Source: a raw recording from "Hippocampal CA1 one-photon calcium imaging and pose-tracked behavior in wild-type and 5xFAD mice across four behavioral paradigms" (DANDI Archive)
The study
A collection of 201 sessions from 47 mice in open fields and a contextual fear task, made for asking how CA1 cells represent place, movement, objects and context across days, genotypes and treatments (saline or the NMDA-receptor blocker MK-801).

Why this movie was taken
One routine session of many, not chosen for its content. Mouse F08 (male, 12 months, hemizygous 5xFAD amyloid model) freely explores a round 98 cm arena on day 3 of 3, one day after MK-801 (0.3 mg/kg); no injection today. A head-mounted miniscope images dorsal CA1 through a GRIN lens; GCaMP6s brightens as calcium rises in neurons. Left: fluorescence, fixed contrast. Right: local dF/F above each pixel's 30th percentile, diffuse background subtracted (black 0, white +40.6%), so field-wide changes show only on the left. The 59.43 s excerpt starts 640 s into the session; 178 frames, each averaging 10 (about 0.34 s); 2.48 µm per pixel. Authors' motion-corrected, lossy video: blocky texture, brief events blurred. The behaviour camera is not shown. Speed peaks near 2-4 and 38-40 s; centre zone 28.0-39.3 s; by the wall from 41.6 s; auto-scored rearing mainly 40.8-44.1 and 44.5-57.8 s.

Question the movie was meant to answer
Which CA1 cells show calcium changes during free exploration, when, and is there any relation to position, running or rearing?

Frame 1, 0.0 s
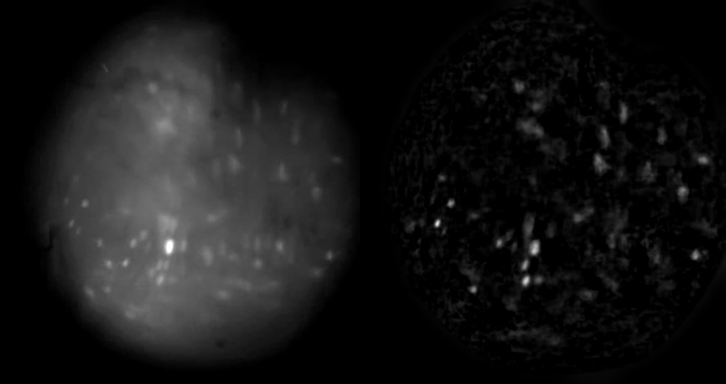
Pyramidal neurons of dorsal CA1 are being filmed in a freely exploring mouse, seen from above through a GRIN lens. They receive input from CA3 and entorhinal cortex. In other work, many fire mainly in particular places, so at any moment only a small fraction is active. Spike bursts open voltage-gated calcium channels, GCaMP6s binds the calcium and brightens, and the signal then decays over a second or more, so each glow reports recent firing rather than single spikes. The test is whether these calcium rises follow position, running or rearing in an aged amyloid-model mouse a day after NMDA-receptor blockade; one animal cannot separate genotype from drug history.

At the start, activity is sparse. A small group of neighbouring neurons in the lower middle of the field stands clearly above its own baseline, including the brightest cell in the raw view, and a few compact cells near the edges are also raised. Weaker, elongated or blurred signals elsewhere probably come from cells out of focus, or from dendrites. The broad raw glow is mostly diffuse neuropil and out-of-focus fluorescence, so it says little about firing. One frame cannot show whether the raised cells are starting a transient or decaying from one.

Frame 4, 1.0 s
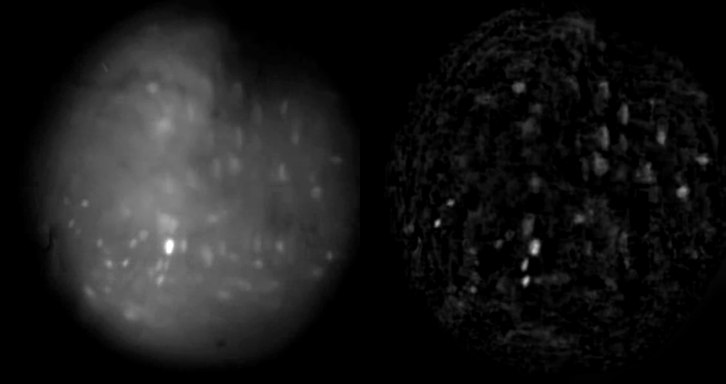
Calcium is rising broadly through the CA1 tissue while individual cells go different ways. The diffuse raw glow climbs step by step over the second, most clearly in the upper and central tissue. It probably sums calcium in dendrites and in many out-of-focus somata, so I was too dismissive of it earlier: it says little about any one cell but may track population drive. The rise comes just before the 2-4 s speed peak, though one such coincidence does not link it to running, and blood-volume or focus changes could contribute.

The lower-middle group stays raised, as expected if its neurons keep firing or if GCaMP6s is clearing slowly. The small cells at the left edge and one at the lower right edge fade, consistent with decaying transients, although subtracting a rising background may exaggerate this. Several cells on the upper right strengthen modestly instead, so the active set is shifting gradually, with no abrupt new transient.

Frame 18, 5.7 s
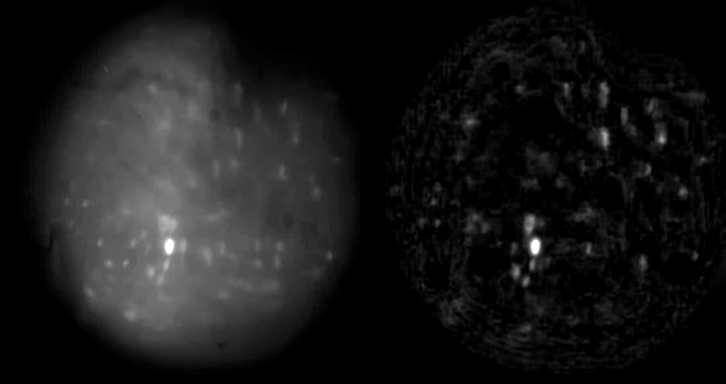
The lower-middle neurons now behave as separate units, so my earlier description of one group staying raised was too simple. The two small cells beneath the brightest neuron lose calcium and are nearly at baseline by 4 s, consistent with GCaMP6s clearing after firing stops. The broader, blurrier cell above rises between 1.3 and 2.0 s and holds a plateau through the 2-4 s speed peak, probably through repeated firing. As the mouse speeds up, three cells that had been fading flare again by 2.0-2.7 s: the lower-right edge cell, the left-edge cell and a small cell below it. An upper-right cell also strengthens and stays raised.

The sharpest change comes last: between 4.7 and 5.4 s the brightest neuron jumps from about 26% to beyond the 40% display ceiling, probably from a fresh burst. The mouse is slowing and has been by the wall since 4.3 s; the jump begins just before the rear scored at 5.4-7.0 s, so that rear cannot have started it. By 5.7 s the lower small cell begins to recover and two others appear beside it, one about 20 µm from the upper small cell, which stays down. That selectivity fits input to individual neurons better than spillover or a focus shift, though neither is excluded.

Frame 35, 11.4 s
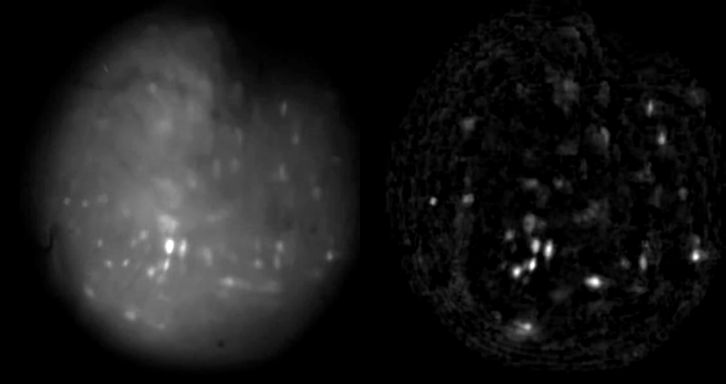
Activity spreads through the lower-middle neurons in steps while the mouse stops by the wall. The small cells beneath the brightest neuron and a cell near the bottom of the field switch on nearly together at 5.7-6.4 s, during the rear scored at 5.4-7.0 s, so a rearing or stopping signal could recruit them. The signal to the right of the brightest neuron then builds in two parts: its upper part jumps at 6.0-6.4 s, and its lower part, about 13 µm away, climbs from 7.4 to 9.4 s. These are probably two overlapping neurons. The small cell to the lower left is strongest near 8.4-9.1 s. This staggering argues against a focus shift or spillover as the sole cause.

The brightest neuron stays at the display ceiling until 10.4 s, then falls to 31% by 11.4 s, just after the mouse leaves the wall at 10.2 s. Firing tied to that wall location would fit, but one visit cannot show it.

Elsewhere, the lower-right edge cell rises repeatedly, the bottom cell peaks again near 10.4 s, and a lower-centre cell switches on between 10.4 and 11.1 s, while two upper-right cells stay raised. These later rises need no rearing, because none is scored between 7.0 and 11.4 s.

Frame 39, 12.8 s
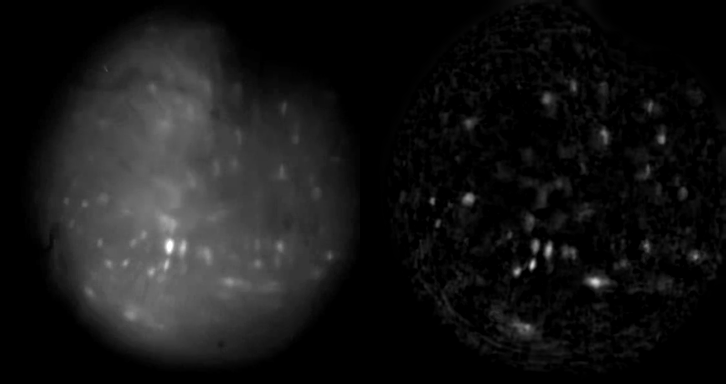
Calcium is now clearing from much of the active set, probably because these neurons have stopped or slowed their firing. The lower-middle neurons dim gradually together, while the lower-right edge cell falls from 36% to 16% within about 1.4 s, a plausible GCaMP6s decay. A neighbour toward the centre fades sooner. The lower-centre neuron that switched on abruptly stays high with only slight loss, so its firing probably continues.

The diffuse raw glow falls too, most clearly in the upper and central tissue. That could reflect less population drive, but blood volume or focus could also dim everything. Neither explains the cells that go the other way: a faint pair just right of the lower-middle group emerges from 12.1 s, a left-side cell strengthens modestly, and an upper-central cell is weakly raised from 12.1 s. Turnover therefore continues as overall activity ebbs. A brief rear is scored at 12.3-12.9 s, but the fading and the new weak signals both begin before it, so it cannot have started them.

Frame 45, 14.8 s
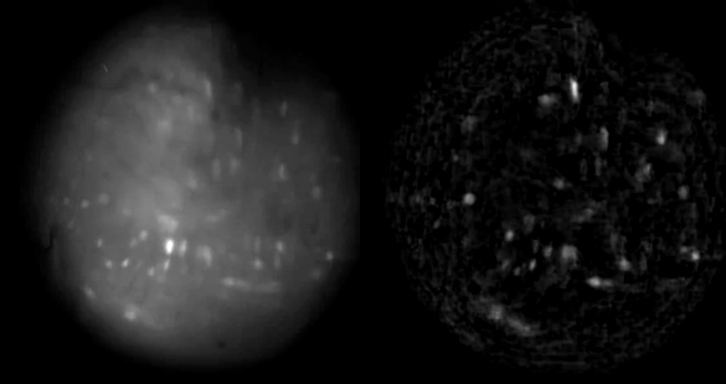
Activity is moving between CA1 neurons. One upper-central neuron, weakly raised at 12.8 s, brightens steeply between 13.1 and 13.8 s, then holds near that level to 14.8 s. A burst followed by continued firing, or by slow GCaMP6s clearance, would give this shape. The cell lies along a sharp brightness border, where tissue movement could create false signal, but the tissue shifts sideways by less than about 2.5 µm and the cell's blurrier neighbour stays fairly steady, so a real transient is more likely.

The lower-middle neurons keep fading over the two seconds, extending the earlier decline. The faint pair to their right holds or strengthens slightly, a small cell on their upper left emerges by 13.8 s, and a lower-right cell joins around 14.4 s as the lower-right edge cell recovers. The lower-centre neuron dims only slowly. These opposite courses fit changing input to individual cells better than a uniform focus or blood-volume change. The upper-central burst comes just after a scored rear that ended at 12.9 s, while the mouse is away from the wall; one pairing cannot link them, and place tuning remains possible.

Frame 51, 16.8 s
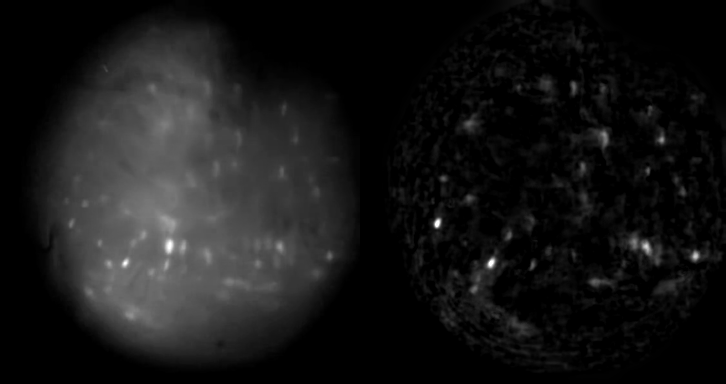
New CA1 neurons are being recruited one after another while earlier ones lose calcium. A neuron left of the lower-middle group, near baseline at 14.8 s, starts rising at 15.1 s, is high by 15.4 s and stays high to 16.8 s, as expected if a burst is followed by further firing. A rear is scored at 15.4-16.0 s, so the cell fires around its start but begins just ahead of it. The left-edge cell that was raised at the start of the movie returns at 16.1 s and is bright by 16.5 s. At 16.8 s a lower-right cell switches on abruptly beside a neighbour that has been creeping up since about 15.4 s. Shared input could recruit such neighbours, but their different starts suggest separate neurons. The raw glow dims in the same frame, so a small focus change might contribute.

The upper-central neuron decays over the two seconds, consistent with GCaMP6s clearing once firing slows. The faint pair right of the lower-middle group also fades, so its strengthening was brief. The new cells are widely separated, so activation does not simply spread through adjoining tissue. A sequence of place-tuned cells along the mouse's path is possible but untested.

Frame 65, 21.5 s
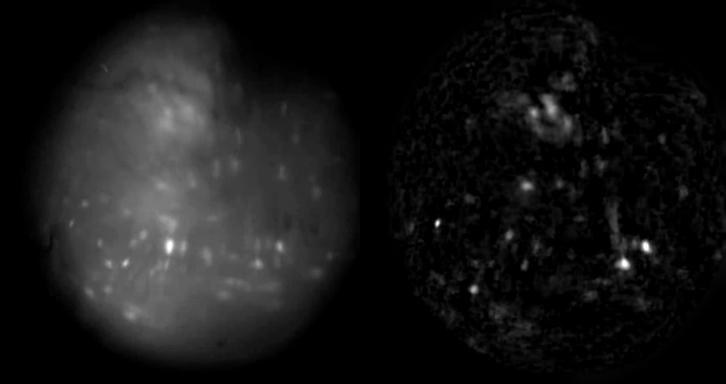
CA1 activity nearly dies down, then a new set of neurons lights up. The neuron left of the lower-middle group loses calcium over about four seconds, and the left-edge cell stays bright to about 20.8 s before starting to fade, so their firing probably stops at different times. The upper-central neuron seen at 13-15 s fires again from 17.8 s, and a cell about 50 µm beyond it rises at 19.1 s; both fade within two or three seconds.

The lower-right neuron peaks early and stays raised throughout. Its nearest neighbour in the same row began rising about a second before it and falls to a quarter of its level by 20.8 s, so these are separate neurons. The fainter, evenly spaced spots farther along could still be weak cells or optical repeats.

Between 20.8 and 21.5 s a neuron just below switches on abruptly, with a faint streak that is probably a dendrite. In the same two frames a curved patch of upper tissue brightens, also in the raw glow, as do a small cell at the lower left and a spot near the centre. Such near-simultaneous onset across the field, with no sideways tissue shift to explain it, suggests shared input, although focus could contribute. No rear or zone change is scored here.

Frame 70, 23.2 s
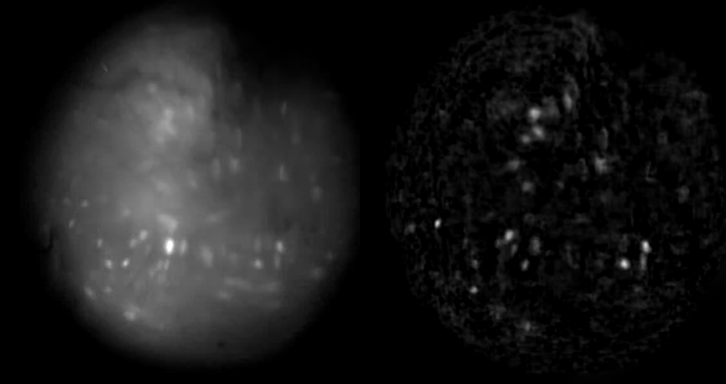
The two lower-right neurons are now losing calcium, while weak activity returns around the lower-middle group. In the neuron that switched on at about 21.5 s, the streak fades almost completely by 22.8 s, to roughly a tenth of its peak, while the soma keeps about two thirds. If the streak is its dendrite, this fits faster calcium clearance in a thin process with a high surface-to-volume ratio, although focus could contribute. An elongated signal appears below the other lower-right neuron at 22.5 s, where a cell was active at 6-12 s, so that neuron has probably fired again.

The curved upper patch breaks up: its lower rim fades by about 22.5 s, leaving compact spots, one of which holds or recovers. Several neurons with different time courses now seem likelier than one diffuse dendritic signal. From 22.5 s, small cells to the upper left of the brightest neuron strengthen, and that neuron recovers slightly. The mouse is picking up speed, but no rear is scored and it reaches the wall only at 23.2 s, so arrival there cannot explain this turnover.

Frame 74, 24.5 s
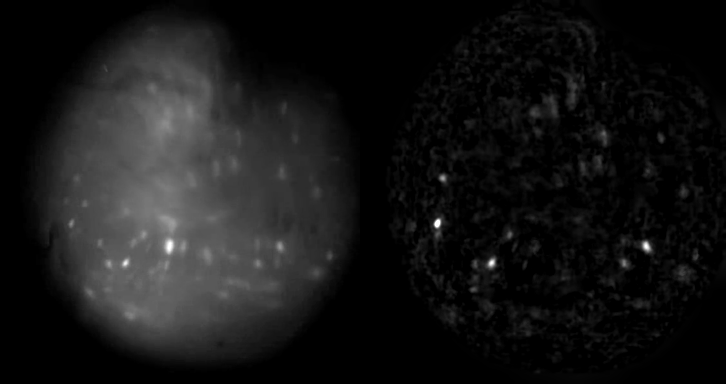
CA1 activity is shifting from the upper tissue to a few separate neurons as the mouse reaches the wall and speeds up. The compact spots of the upper patch lose calcium steadily and are almost gone by 24.5 s, as expected if firing stops and GCaMP6s clears. The small cells to the upper left of the brightest neuron fade too, so their recovery was brief.

Three neurons on the left go the other way. The left-edge cell, already raised, jumps between 23.5 and 23.8 s and stays high, probably through renewed bursting. A cell above it emerges by 24.2 s, as does the neuron left of the lower-middle group, active earlier from 15.4 s; the latter climbs steeply to 24.5 s.

The lower-right pair, which I described as declining together, now diverges: one keeps fading, while the other brightens by 24.2 s after the elongated signal below it fades.

The mouse is in the wall zone at 23.2-24.8 s. The left-edge cell, the neuron left of the group and the brightening lower-right neuron were all active at 16-20 s, when it was away from the wall, so being by the wall alone does not explain them. Movement, heading or specific locations remain possible.

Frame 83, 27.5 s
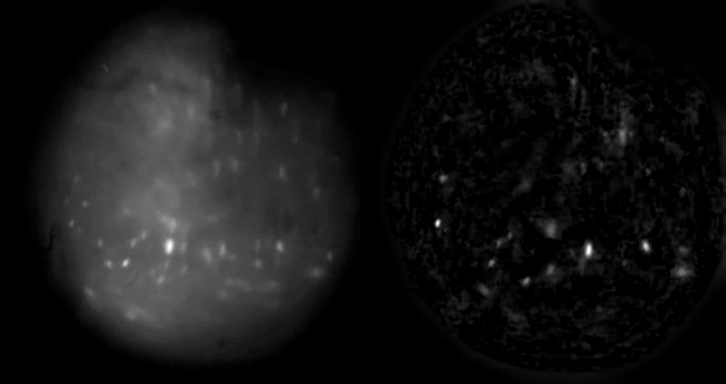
CA1 activity is passing from the neurons raised at 24.5 s to one between the lower-middle group and the lower-right pair. This cell is faintly raised at 25.2 s and brightens to near the display ceiling by 27.2 s. Such a slow climb probably reflects repeated bursts adding calcium faster than it clears, since one burst would rise faster. The climb begins as the mouse runs away from the wall, with speed averaging 14 cm/s at 24-26 s and 9 cm/s at 26-28 s. A small cell beneath the brightest neuron also rises at 25.5 s, but is dimmer by 27.5 s.

Meanwhile the neuron left of the lower-middle group falls to under half its 24.5 s level, and the left-edge cell dims more slowly, so its firing probably tapers off. The lower-right pair both decline, then the brighter one partly recovers.

At 27.5 s blurry signals appear above the lower-middle group and, with a streak, in the upper right. The raw glow drops as the mouse slows, without a sideways tissue shift, so a focus change is the main alternative to real activity here. The steady climb precedes centre entry at 28.0 s; place, approach or running could drive it.

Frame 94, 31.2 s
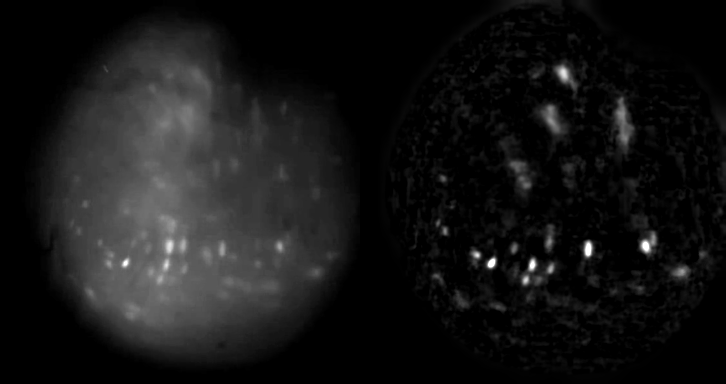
A broader set of CA1 neurons becomes active after the mouse enters the centre at 28.0 s, but the cells join in stages. A small cell below and right of the brightest neuron, already rising at 27.5 s, is strong by 28.2 s. The upper-central neuron that fired at 13-19 s fires again at 28.2-29.6 s. By 29.6 s, the neuron left of the lower-middle group and the brighter lower-right neuron have strengthened sharply, and more lower-middle cells join by 31.2 s. The brightest neuron itself stays near baseline, so spillover from it cannot explain its neighbours.

The cell that climbed before entry stays high, while the left-edge cell fades, so entry does not drive all cells alike. The largest step, at 29.6-30.6 s, comes as the mouse slows from about 7 to 1 cm/s rather than at entry. A central place signal, or stopping there, is plausible, but one visit cannot establish it.

In the upper tissue, blurry patches emerge at different times, probably from out-of-focus cells or dendrites. The upper-right streak fades by 28.9 s, then returns much stronger at 29.9 s and outlasts a second. The tissue does not shift sideways then, so movement is unlikely there.

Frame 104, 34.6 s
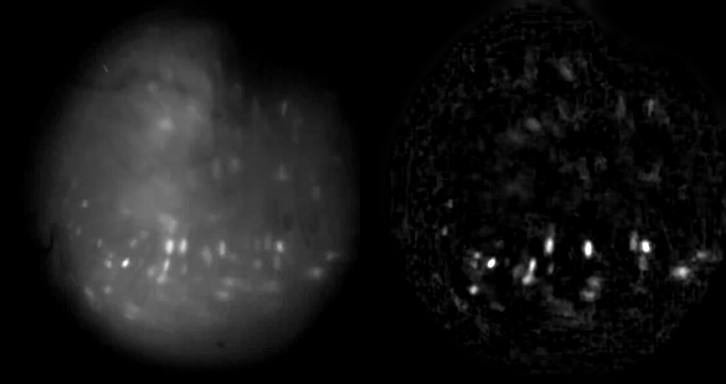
CA1 activity narrows to a few lower neurons that hold their calcium while the mouse sits nearly still in the centre, averaging about 1 cm/s. The cell that climbed before entry, the brighter lower-right neuron and the neuron left of the lower-middle group remain strong throughout, probably through repeated firing, since GCaMP6s should fade over this time without it. The upper part of the signal right of the brightest neuron jumps at 31.6-31.9 s, strengthens to 33.6 s and stays raised, and a cell inward of and below the lower-right edge cell also brightens by then. Two blurry lower-centre signals emerge from about 32 s, one where a neuron fired at 11 s, and a small cell below the neuron left of the lower-middle group is clear from 33.2 s.

The upper tissue goes the other way: its streak is nearly gone by 32.2 s and its patches by 33.6 s, as expected if those cells or dendrites stop firing. Being in the centre therefore does not sustain all the cells that joined after entry. The persistent cells fit a place signal held while the mouse lingers; in head-fixed mice CA1 place cells keep encoding location during immobility [PMC13400744]. One visit without a path cannot show it here.

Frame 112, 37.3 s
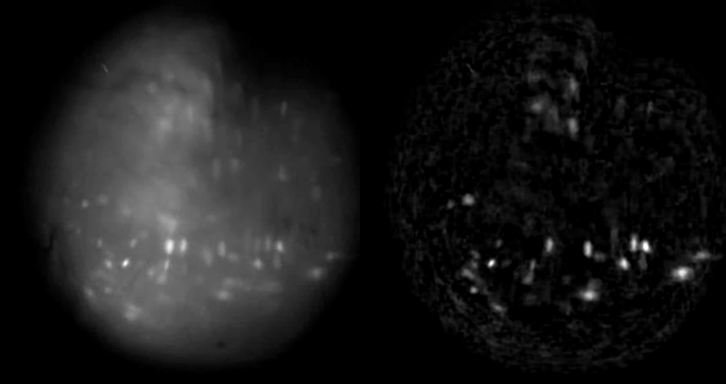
CA1 activity is turning over again while the mouse stays in the centre, at first almost still. Between 34.9 and 35.6 s, three well-separated neurons brighten abruptly: one on the left side, one in the upper centre and one just below the row of lower-right cells. All remain raised to 37.3 s, probably because initial bursts are followed by more firing or slow GCaMP6s clearance. The last lies exactly where a neuron with a streak fired at 21.5 s and shows a similar faint streak, so it is almost certainly the same neuron. The streak peaks near 36.3 s and has lost about 40% by 37.3 s, while the soma loses little, which supports a dendrite with faster calcium clearance.

A lower-centre cell strengthens by 36.3 s, then the left neighbour of the brighter lower-right neuron by 36.9 s. Meanwhile the neuron left of the lower-middle group, the signal right of the brightest neuron and the cell that climbed before entry lose calcium, weakening my idea that they sustain one central signal. With so little walking, changing heading or internal input may drive the change as well as location. Upper patches return at 37.3 s, just before the listed speed peak.

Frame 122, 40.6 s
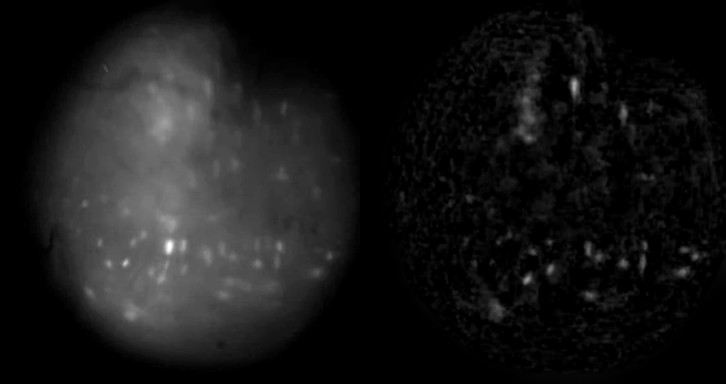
CA1 activity switches sets as the mouse runs and leaves the centre. Most neurons active at 37.3 s lose calcium, including the lower-right cells, the cell inward of the lower-right edge and, more slowly, the left-side cell. The decline starts at about 37-38 s, before centre exit at 39.3 s. It is also clear when each cell is compared with its immediate surroundings in the raw view, so subtraction of the diffuse glow does not create it. Firing probably stops as the mouse moves off. The cell that climbed before entry fades more slowly and remains raised.

The diffuse raw glow does the opposite and stays high through the run, as it was during the faster spells at 2-4 and 24-26 s. Population drive, blood volume or focus could link it to running.

A different set then rises: the upper-central neuron that fired at 13-19 and 28-30 s is strong again by 39.6-40.3 s, an upper-right cell follows, and two small cells beneath the brightest neuron strengthen by 40.0 s. A diffuse upper patch joins at 40.3-40.6 s, probably out-of-focus cells or dendrites. Running does not raise all cells together; place and speed change together here and cannot be separated. These rises precede the rear scored from 40.8 s.

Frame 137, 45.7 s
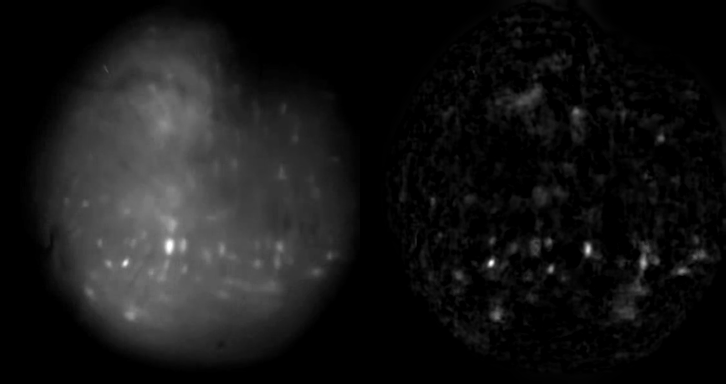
CA1 activity first ebbs as the mouse reaches the wall, then a few lower neurons become strongly active. The upper-central neuron and the lowest of the small cells dim by 42.3 s, while the small cell below and right of the brightest neuron merely holds, so being by the wall from 41.6 s and auto-scored rearing do not immediately raise this population. The upper-right cell decays more slowly, and the diffuse patch breaks into shifting faint signals.

At 43.0-43.3 s that small cell strengthens, the neuron left of the group rises, the lower-right edge cell returns and the row of lower-right neurons brightens weakly. By 44.0 s the cell that climbed before centre entry jumps abruptly. It and the left neuron stay high, suggesting bursts with continued firing or slow GCaMP6s clearance, while the small cell fades. Several of these are the same cells, at the same sites, that were active in the centre, so a purely central signal is unlikely for them.

A lower-right neuron joins by 45.0 s, with a blurry signal below it at 45.7 s, perhaps dendrite or out-of-focus cells. The rises begin late in one scored rear (40.8-44.1 s) and continue into the next, from 44.5 s, so they fit wall location or rearing, which overlap here.

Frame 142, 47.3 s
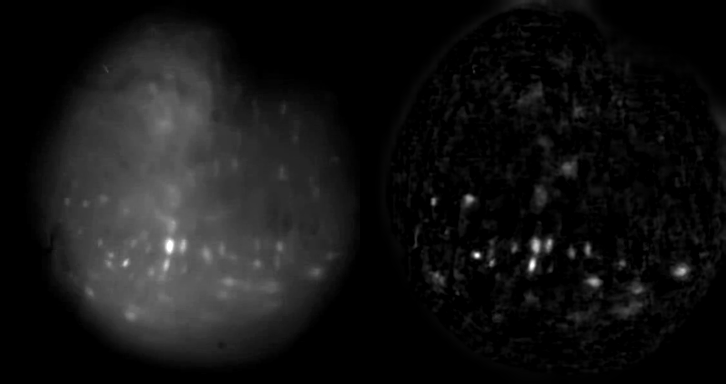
CA1 activity switches sets within a single auto-scored rearing bout, so rearing as a lasting state cannot by itself explain which neurons fire. The brightest neuron and the upper part of the signal to its right jump together by 46.0-46.3 s and stay high, dimming slightly by 47.3 s, as expected if near-simultaneous bursts are followed by more firing or slow GCaMP6s clearance. Shared input is plausible. The blurry cell just above them, active in the first seconds, stays at baseline, which argues against a general focus shift; a fainter blurry signal about 120 µm above the pair does strengthen.

Other cells join later: the left-side cell and a close neighbour of the neuron left of the group emerge by 46.7 s, a lower-centre neuron switches on at 47.0 s, and a small cell beneath the brightest neuron surges by 47.3 s. Meanwhile the left neuron and the one that jumped at 44.0 s lose calcium.

The lower-right neuron fades by 46.3 s while the blurry signal below persists, making out-of-focus cells likelier there than its dendrite. The mouse is nearly still, slowing from about 3 to 1 cm/s, so walking to a new place explains little of this turnover. Heading is a better candidate: in freely moving mice it modulates most CA1 responses [PMC6536526]. It is not shown here.

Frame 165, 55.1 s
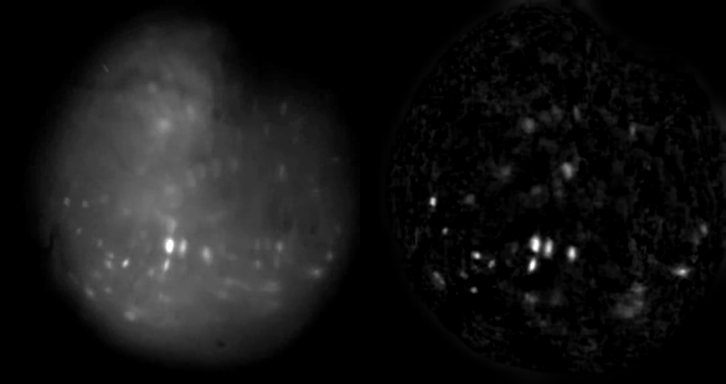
CA1 activity settles from rapid turnover into a compact, lasting set of lower-middle neurons while the mouse stays nearly still by the wall, averaging 1-2 cm/s. Of the pair just right of the group, the nearer cell strengthens by 48.4 s and stays high, while its partner, the one that jumped at 44.0 s, fades. The brightest neuron dips, surges by 50.0 s and remains raised. The signal to its right nearly fades by then, then recovers by 52.4 s, so the two need not fire together. The small cell beneath stays bright throughout. Calcium held for several seconds probably reflects repeated bursts, and because these neighbours follow different courses, spillover from the brightest neuron does not explain them.

Elsewhere, the lower-centre neuron fades, a lower-right cell brightens only briefly near 48.7 s, and a small cell below the neuron left of the group pulses at 50.7 and 52.7 s. A left-edge cell, above the one active at 16-30 s, strengthens as the left-side cell declines.

The auto-scored rearing bout continues through both the turnover and this steadier phase. A rear of 13 s would be long, so the score may include other still postures. The mouse may be lingering at one wall location, but its path is needed to tell.

